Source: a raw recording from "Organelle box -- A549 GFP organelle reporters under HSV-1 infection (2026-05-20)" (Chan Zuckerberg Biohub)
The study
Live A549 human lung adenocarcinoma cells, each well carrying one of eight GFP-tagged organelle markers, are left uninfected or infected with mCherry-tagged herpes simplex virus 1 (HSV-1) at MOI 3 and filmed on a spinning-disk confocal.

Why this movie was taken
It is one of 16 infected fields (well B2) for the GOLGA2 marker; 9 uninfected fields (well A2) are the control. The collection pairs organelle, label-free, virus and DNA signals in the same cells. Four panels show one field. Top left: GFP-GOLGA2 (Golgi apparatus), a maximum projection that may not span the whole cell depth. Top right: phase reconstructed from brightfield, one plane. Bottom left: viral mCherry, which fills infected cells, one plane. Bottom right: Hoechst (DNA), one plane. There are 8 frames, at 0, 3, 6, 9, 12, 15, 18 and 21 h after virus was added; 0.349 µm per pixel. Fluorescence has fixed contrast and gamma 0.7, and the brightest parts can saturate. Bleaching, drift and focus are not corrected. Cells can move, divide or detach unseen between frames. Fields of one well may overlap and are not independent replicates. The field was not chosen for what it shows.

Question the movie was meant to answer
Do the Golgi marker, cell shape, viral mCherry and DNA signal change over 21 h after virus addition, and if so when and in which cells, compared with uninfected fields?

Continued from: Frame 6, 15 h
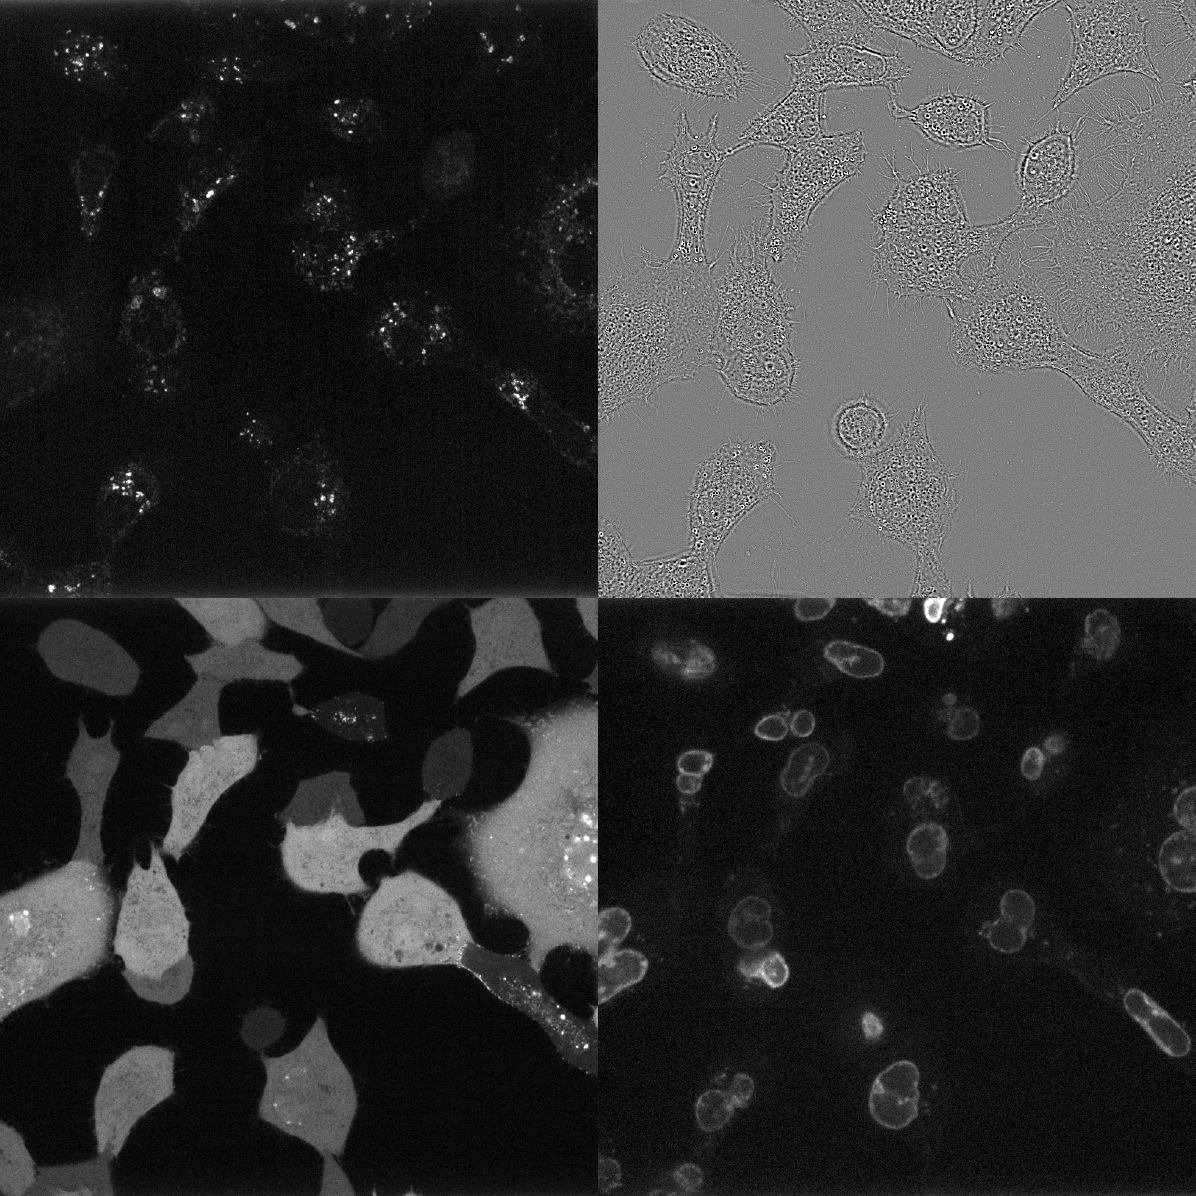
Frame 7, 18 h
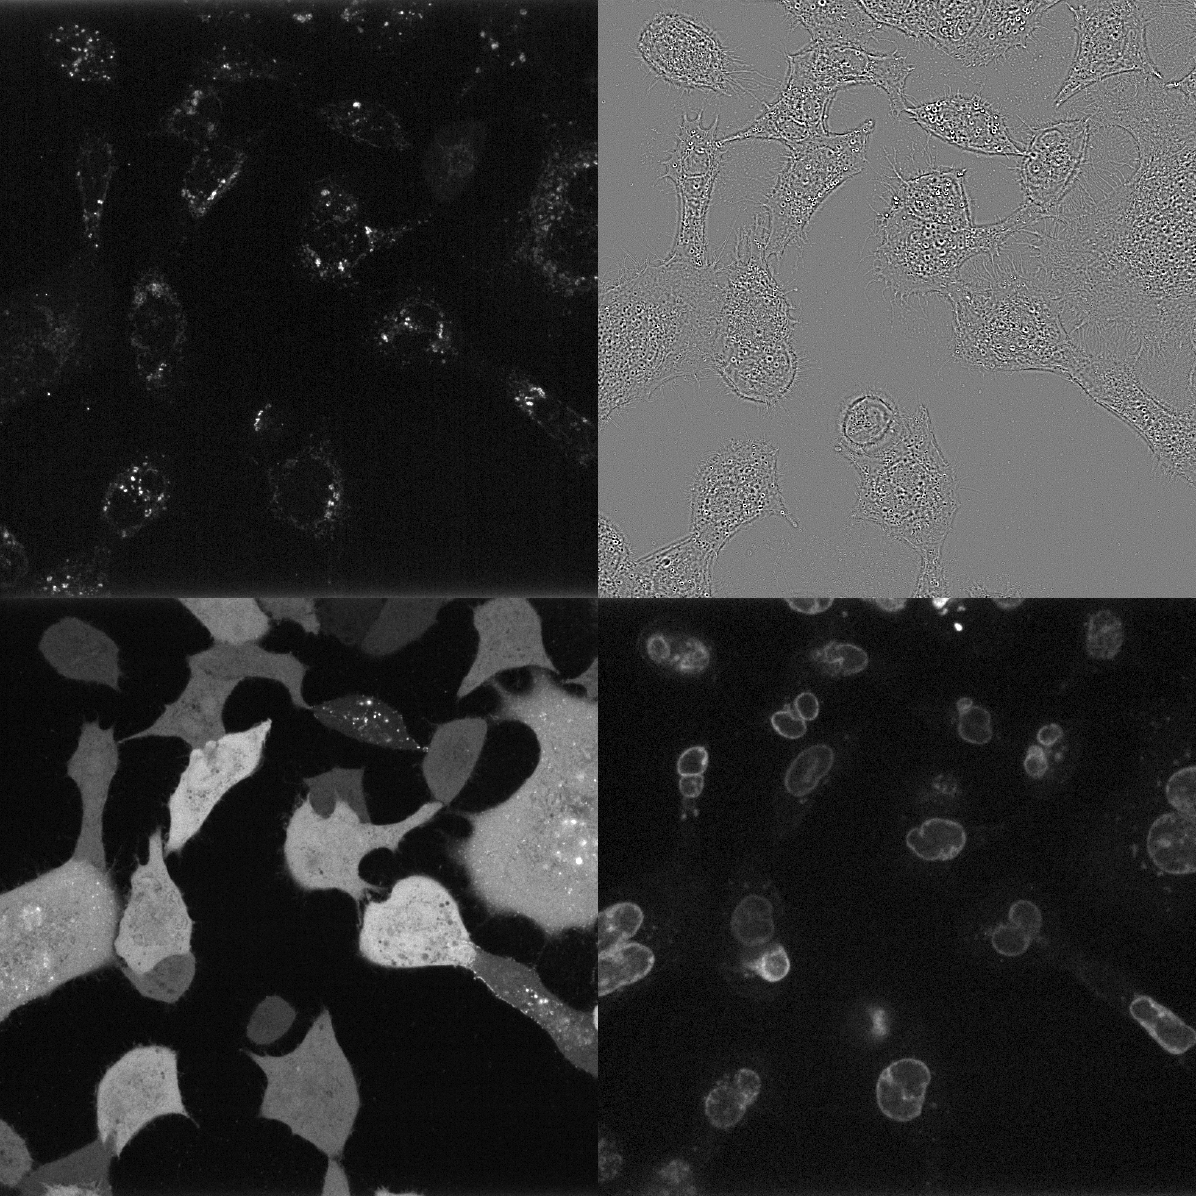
Infected cells are still building up viral protein, and their Golgi is breaking down even in the cells that had kept it longest. The lower-left cluster has opened into puncta around the nucleus, and the upper rounded cell, now elongated, retains one bright GOLGA2 spot among fine fragments. The other lower cell resists more: its fragments stay on one side of the nucleus over a faint perinuclear haze. Lost stack linkage or microtubule anchoring probably continues. Uninfected fields imaged in the same way keep bright, compact clusters, so bleaching is a minor cause of the dimming.

mCherry has levelled off in the central-island cell, but the large central and upper wedge-shaped cells brighten past it and the lower-left cell approaches it, so the plateau I suggested at 15 h is cell-specific rather than a shared ceiling. The central cell is only about 6% smaller in outline, too little to explain its rise by concentration alone.

In the upper elongated cell, mCherry puncta spread out as its Golgi scatters; some lie within the Hoechst-rimmed nucleus, others in the cytoplasm and at the tip touching the oval cell, resembling the right-hand contact. Nuclear assembly and membrane traffic may therefore both contribute. The oval cell's mCherry keeps rising, so its recovery holds.

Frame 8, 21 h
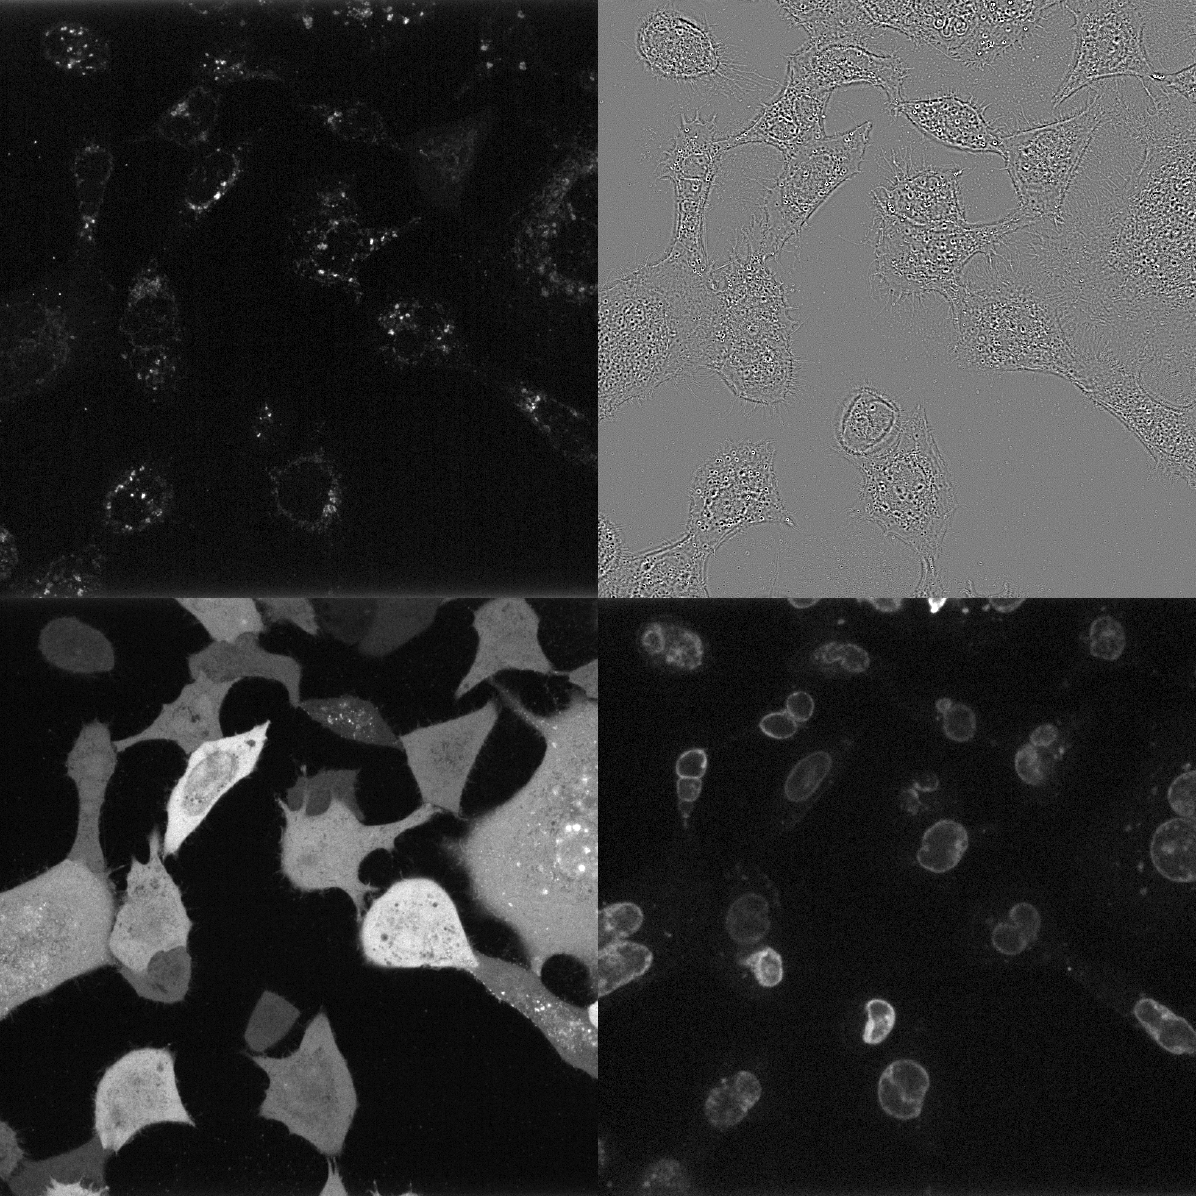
The infected cells are now in a late phase: viral protein still rises in both lagging and the brightest cells, and the Golgi stays dispersed without lysis or obvious detachment. The once-blebbing oval cell has spread into a triangle and its mCherry has risen by about two thirds; the large central and wedge-shaped cells, already brightest, gain about a fifth more, while the left-edge, spindle-shaped and central-island cells barely change. The small cell above the lower pair has begun to spread too, and its sharply resolved nucleus now shows a Hoechst rim around a dark interior. Its irregular nucleus at 15 h, which I put down to stress, was therefore probably infection seen partly out of focus.

GOLGA2 in the upper elongated cell has lost its last bright spot, and its mCherry puncta are finer. The elongated right cell gains diffuse mCherry, while the bright lining at its central contact has largely gone, so that accumulation was transient or left the optical plane.

The upper wedge-shaped cell's nucleus now stands out as mCherry-poor, perhaps from cytoplasmic accumulation or a focal shift. Uninfected fields at the same hour are nearly confluent, with compact bright GOLGA2 and filled nuclei, so the dispersal and the rims belong to the infected well rather than to time or imaging.

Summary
HSV-1 turns the nucleus into a replication site and draws on the host's secretory membranes. At 0 h most cells kept GOLGA2 in one compact juxtanuclear cluster and none made detectable mCherry. Expression was asynchronous: a few cells at 3 h, several at 6 h, most by 9 h, and the last clear holdouts by 15 h. Hoechst withdrew to nuclear rims and partitions from 3 h in the first cells and later in the others, probably because replication compartments displaced chromatin.

The Golgi came apart over a longer period. Clusters shrank or split in a few cells at 6 h, including the large central cell before its mCherry was detectable, broke up in more cells from 9 to 12 h, and the lower-left cell opened its cluster only between 12 and 18 h. Lost stack linkage or microtubule anchoring could explain this, but neither was imaged. Many cells contracted at 3–6 h and later respread, including one that was blebbing at 12 h. At 21 h most cells remained attached, with mCherry retained and GOLGA2 scattered.

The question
Yes, with limits. All four signals change in this field and not in the same way in three uninfected fields. mCherry rises from 3 h and stays at background in the controls. Hoechst marginates from 3 h and is widespread by 12–15 h; control nuclei stay filled. Large clusters hold 94% of the bright GOLGA2 area at 0 h, 53% at 9 h and about 20% from 15 h, against 91–98% throughout in the controls, whose brightness holds, so bleaching is a minor factor. Cells cover 68% of the field at 0 h, 53% at 6–9 h and 64% at 21 h, while control cells spread from 61–70% to over 90%. A second infected field agrees. Dispersal broadly accompanies expression but does not track mCherry level: the lower-left cell stayed clustered while expressing at 9–12 h, the large central cell loosened first, and three large cells had diffuse or granular GOLGA2 from 0 h. The 0, 6, 12 and 21 h frames show this best. Each condition is one well, so well effects, and effects of the inoculum apart from replication, are not excluded.

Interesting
1. Contraction preceded detectable mCherry in many cells and then partly reversed. Uninfected fields did not contract, so early infection or something in the inoculum probably drives it. The reversal is clear, the cause is not. Compare mock-inoculum and UV-inactivated-virus wells at short intervals.

2. Bright mCherry foci formed inside Hoechst-rimmed nuclei: in the elongated right cell from 9 h, after dark compartments at 6 h, and in the right-edge and left-edge cells from 12 h. They sit apart from GOLGA2. Other mCherry puncta lay in the cytoplasm, at cell surfaces and near the upper rounded cell's Golgi. Nuclear assembly or aggregation of the tagged protein, plus later membrane traffic, could explain the two pools. I am fairly sure of the nuclear position and unsure of the mechanism. Identify the tagged protein, and label ICP8, capsids and TGN46.

3. Early expressers were overtaken: the spindle-shaped and central-island cells stayed within about 6% of their 15 h level, while the large central and upper wedge-shaped cells rose by about two thirds and became brightest. Output may depend on cell state or viral dose, but thickness and focus could contribute. Confidence is moderate for the ranking and low for the cause. Measure whole-cell mCherry in z-stacks alongside viral genome counts.

